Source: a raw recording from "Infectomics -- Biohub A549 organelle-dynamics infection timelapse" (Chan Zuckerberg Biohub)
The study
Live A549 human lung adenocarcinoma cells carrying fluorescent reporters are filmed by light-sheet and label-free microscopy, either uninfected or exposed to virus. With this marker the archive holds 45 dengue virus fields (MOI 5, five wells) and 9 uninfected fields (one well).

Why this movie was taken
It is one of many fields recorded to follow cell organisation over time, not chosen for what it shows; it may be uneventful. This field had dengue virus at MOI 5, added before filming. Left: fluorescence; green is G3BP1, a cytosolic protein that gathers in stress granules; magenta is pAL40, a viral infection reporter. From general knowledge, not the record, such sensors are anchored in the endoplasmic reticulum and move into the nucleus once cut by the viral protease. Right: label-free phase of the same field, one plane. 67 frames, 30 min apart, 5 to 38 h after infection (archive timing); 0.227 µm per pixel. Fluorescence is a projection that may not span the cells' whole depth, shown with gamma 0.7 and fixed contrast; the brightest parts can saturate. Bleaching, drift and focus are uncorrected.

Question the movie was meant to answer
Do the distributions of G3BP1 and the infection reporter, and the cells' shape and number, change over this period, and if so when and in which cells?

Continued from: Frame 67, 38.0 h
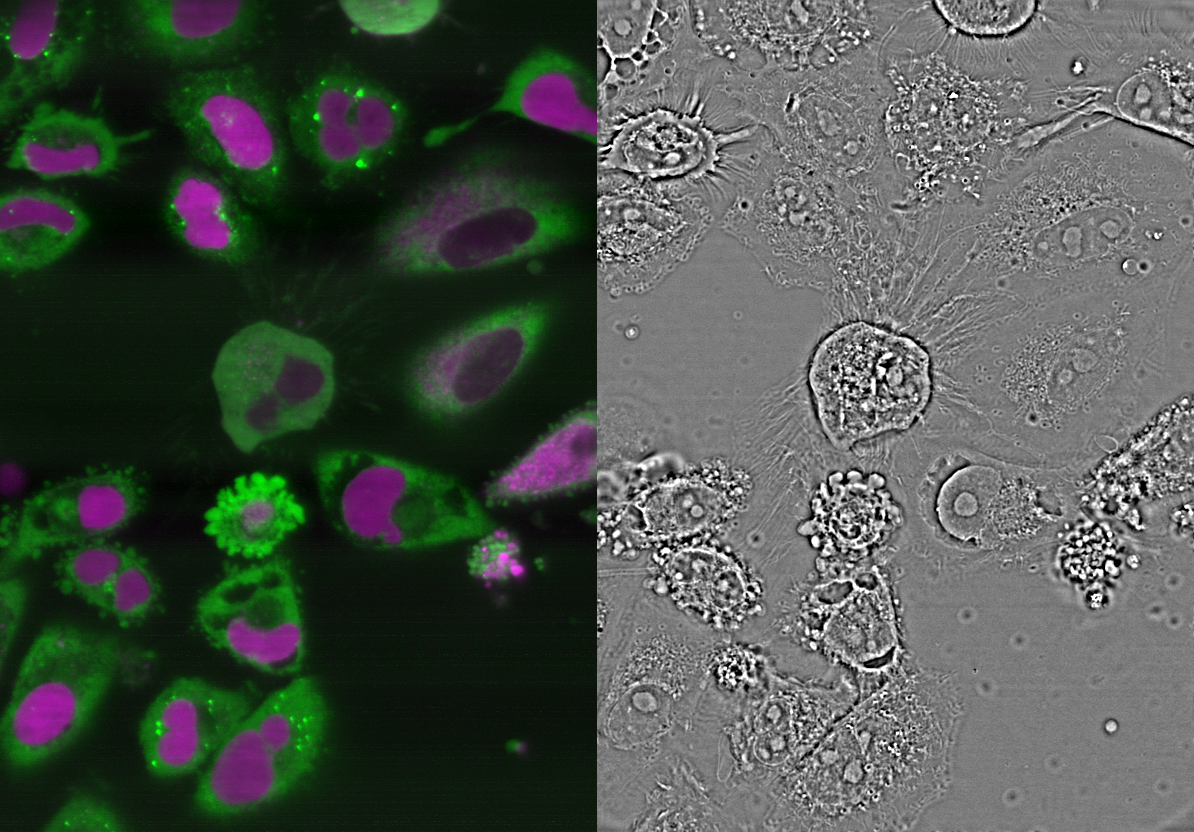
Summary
Dengue protease, made as the viral genome is translated at the ER, probably cuts pAL40 and lets it enter nuclei. G3BP1 separately condenses when translation initiation stalls. At 5 h pAL40 was mostly perinuclear and G3BP1 diffuse. Nuclear pAL40 rose from 9 to 10 h in a few cells, was widespread by 15 h, peaked near 20 h and then slowly fell. In two cells it jumped across a division, at 10 h and 12 h, but one cell stayed dark, divided around 29 h, and left daughters with only weak nuclear signal, so mitosis may speed loading but is not enough for it.

G3BP1 granules, probably stress granules, appeared from about 13.5 h in pAL40-positive cells, then cleared, recurred or persisted on separate schedules. Infected-looking cells still moved and divided. Blebbing and contraction recurred from about 15 h, and rounded G3BP1-free spaces from 29 h; both often reversed. Clear losses came late: one cell, among the first to show nuclear pAL40 and the first to form granules, lost its contents by 35 h, while others fragmented by 35.5 and 37.5 h.

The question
Yes, both reporters and cell shape change. The pAL40 shift is clearest, comparing 5, 15 and 20 h: nearly every cell gains nuclear signal except the dark lineage and one edge cell, whose nucleus is dark when it spreads at 33 h. In two uninfected fields compared at sampled times, nuclei stay dim to 38 h and clear G3BP1 granules do not appear, so both changes go with virus exposure; pAL40 puncta fade there too, so puncta loss is not informative. G3BP1 granules occur in many pAL40-positive cells but at different times (13.5 to 15 h, 16.5 h, 20 h, 24 h, 30.5 h, 38 h), and I saw none in the dark lineage. Shape changes become frequent after 21 h and include collapse, blebbing and swelling. Occasional blebbing also occurs in uninfected fields, and the edge cell blebbed for some 20 h and survived, so blebbing is a poor sign of death. Number changes both ways: division, probable fusion, probable death, and traffic across the edges, so net survival cannot be judged. The uninfected fields come from one well; an independent infection marker is still needed.

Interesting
1. Granules cycle in single cells: the kidney-nucleus cell fills by 16.5 h, is nearly smooth by 18 h, and refills at 20 h, out of step with its sister. A lobed-nucleus cell instead holds granules for 15 h, clears them by 32.5 h and re-forms them at 34 h. Liver cells infected with dengue repressed translation with few or no granules and baseline eIF2α phosphorylation (PMC5225315), so PKR opposed by GADD34 is only one possibility. I am confident of the cycling, not the mechanism. Test with a live translation reporter, PKR or GADD34 knockout, and cycloheximide, which should dissolve true stress granules.

2. Two central pAL40-positive cells appear to merge at 30.0 to 30.5 h, and one nucleus loses pAL40 while the other gains it until they match. This could be virus-driven fusion or reopening of a cytokinetic bridge. I am confident of merging, unsure of cause. Test with membrane-labelled three-dimensional imaging, mixed two-colour cells, lineage tracing and fusion-blocking envelope antibodies.

3. Contraction and swelling are often reversible: the touching pair's larger cell opens gaps at 25.5 h and closes them by 27 h, the blebbing daughters smooth at 28.5 h after seven hours and bleb again later, and the vacuolated sisters largely clear by 31.5 h. Infected cells may cope with repeated cortical or osmotic stress before dying. I am confident of recovery, unsure of the link to infection. Test with ROCK inhibition, endosome and ER markers, and caspase and membrane-integrity dyes, against uninfected fields.

